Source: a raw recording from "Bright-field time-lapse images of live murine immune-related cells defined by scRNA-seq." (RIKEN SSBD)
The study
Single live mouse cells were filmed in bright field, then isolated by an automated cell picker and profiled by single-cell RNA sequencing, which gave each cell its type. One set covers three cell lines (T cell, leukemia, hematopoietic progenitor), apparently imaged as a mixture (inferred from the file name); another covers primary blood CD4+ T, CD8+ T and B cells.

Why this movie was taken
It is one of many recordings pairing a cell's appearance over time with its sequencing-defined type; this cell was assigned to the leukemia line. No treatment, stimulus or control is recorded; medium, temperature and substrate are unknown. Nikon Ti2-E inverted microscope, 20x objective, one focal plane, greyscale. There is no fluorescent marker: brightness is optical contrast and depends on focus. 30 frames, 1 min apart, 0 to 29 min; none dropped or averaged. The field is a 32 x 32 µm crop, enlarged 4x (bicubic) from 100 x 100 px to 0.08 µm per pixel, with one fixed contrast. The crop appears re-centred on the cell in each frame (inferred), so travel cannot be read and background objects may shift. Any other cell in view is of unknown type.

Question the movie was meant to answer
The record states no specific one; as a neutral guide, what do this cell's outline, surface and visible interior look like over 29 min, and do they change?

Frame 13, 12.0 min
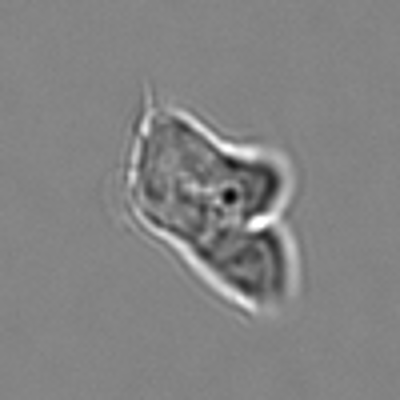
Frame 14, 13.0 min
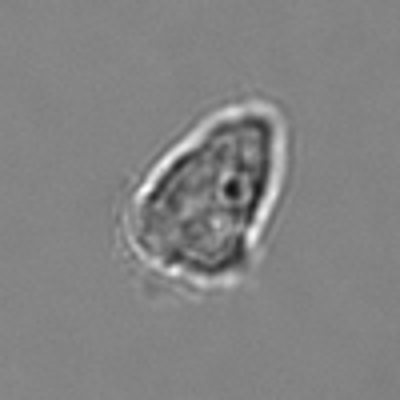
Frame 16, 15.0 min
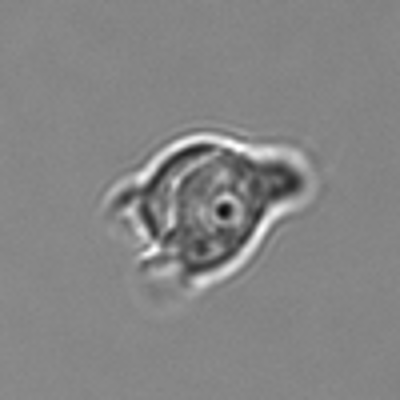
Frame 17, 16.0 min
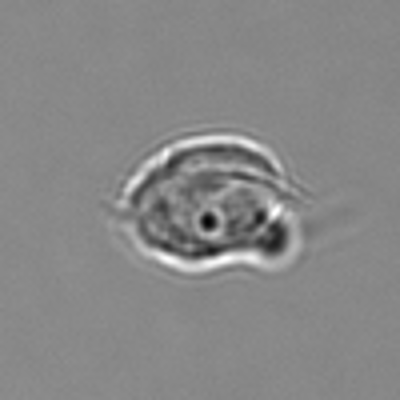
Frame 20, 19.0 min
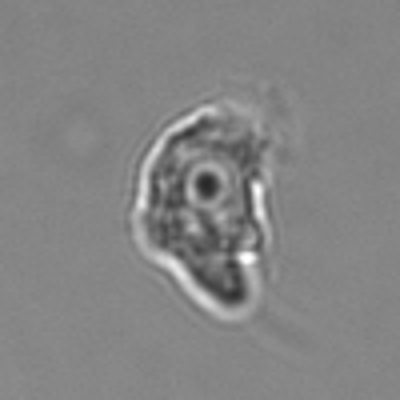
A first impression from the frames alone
The same reset sequence appears twice: compact refractile cell, then two-tipped spindle, then a run with a new layout. The frames show the two most compact states at 10 and 23 min. Each has unusually strong interior contrast and a dark inclusion beside bright patches. One minute after each, at 11 and 24 min, the cell is a spindle with a thin process at both ends, and these are the only clear bipolar spindles in the movie. By 12 and 25 min it is asymmetric again, and the sustained runs at 12-16 and 25-29 min follow. The notes describe each step but do not link the two episodes. Inference: the cell may erase its old axis by standing up or detaching, pass through a brief symmetric state, then choose a new rear. Two episodes could be coincidence, and at 22-23 min the cell was already moving fast, so the link to running is weaker than the link between compact and spindle shapes.

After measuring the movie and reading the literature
Crawling leukemia cell twice shrinks, then becomes spindle-shaped
In this one movie a leukemia cell twice shows its smallest outline and a minute later becomes a two-pointed spindle, but none of five other cells repeats the full sequence, one of the two events keeps the old axis, and a change of tilt or focus could produce much of the look.

What cannot be tested comes first: these files hold one focal plane, one frame a minute and an apparently re-centred crop, so detachment, tilt and running cannot be measured. The test that could be run, whether spindles follow compact frames in other cells, came out against a general rule.

The cell is a crawling leukemia cell with a dark knob at one end and thin veils or spikes elsewhere. The first reader linked a compact cell at 10 and 23 min to a two-tipped spindle one minute later, and inferred that the axis was erased and rebuilt.

The pairing is real here, in two of two episodes of one cell. The smallest footprints are 23 and 10 min, and the most elongated frames are 24 and 11 min. Aspect-ratio ranks hold at five of five segmentation settings and area ranks at four. A permutation gives p = 0.003, but after the pattern had been noticed.

It does not travel. The full sequence is in none of five other movies, all frames viewed. One of three other leukemia cells shows a partial, one-tipped version. Pooled over those three, elongation after small frames is no more than chance (p = 0.30-0.69).

The reset fits one episode of two at best. In the second, the cell is already elongated before the compact frame, keeps its axis within 8°, and its dark lobe has already changed sides. In the first, the axis turns by 60-82°, but 39% of all two-minute windows turn that far. A dark body stays visible at the left edge, inside, then on the right; that it is one body is inference.

Projection and focus could produce much of the look. The rim halo is weakest at 11, 23 and 10 min, and a dark ring inside another leukemia cell is later seen as a side knob. Yet my own reading, tilt, has evidence against it: halo and footprint correlate in four of six movies, not only at these events, and the mask includes the halo; the depth of the darkest point does not follow footprint (rho 0.08). I give tilt 45%, ordinary repolarisation 30%, coincidence 23%.

The record has no text on this and no source paper was found. The nearest paper opened, PMC8173256, already describes T cells losing asymmetry and rebuilding it on a new axis, mean turn 108°. What is left as new is a spindle right after the compact frame, twice in one cell.

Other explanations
1. Ordinary repolarisation: front retracts, cell rounds, polarity is rebuilt elsewhere (the reader's idea, known in T cells). About 30%. For: small footprint; the rear-like knob is on the opposite side after each episode (9 to 12, 21 to 25 min). Against: the dark body persists at 10-11 min; in episode 2 the axis is within 8° across the compact frame and the side had switched before it. 2. Post hoc coincidence in a constantly deforming cell. About 23%. For: pooled p = 0.30-0.69 in other leukemia cells; already elongated at 22 min. Against: the pairing inside this movie is robust to threshold. 3. Splice, repeat or segmentation error as the whole cause: about 2%; the inclusion is seen by eye through both episodes and aspect-ratio ranks hold at all settings. Projection and focus are part of the main explanation.

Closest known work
Nearest: PMC8173256 (opened at passages): migrating T cells (CEM line used) slow, retract the lamellipodium and transiently lose asymmetry before re-establishing it on another axis; 111 repolarisation events, mean angle 108°. Same: compact state then new layout in a lymphoid cell. Differs: fluorescent reporters, 10 s imaging, no two-tipped spindle in the passages read. Left as new: only the spindle right after the compact frame, in one cell. PMC5010735 (opened at passages): zebrafish progenitors alternate runs and tumbles, successive runs differing by 56-68°; other cell type, in vivo, tumbles rich in blebs. PMC9763939 (not opened, abstract start only): amoeboid migration of human B-leukemic cells. PMC2808253 (not opened, abstract start only): microtubules stabilise the T cell uropod.

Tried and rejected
Halo-weighted dipole as a rear marker: noisy, not used. Automatic inclusion track: mis-assigns some frames (20, 21 min), not used for rotation. Background spot search for travel: no consistent landmark. Lagged correlation of area with next-frame aspect ratio: about -0.4 here, but about -0.2, 0.05 and 0.26 in the other leukemia movies. Depth of darkest point as a tilt marker: no relation to footprint in any of six movies.

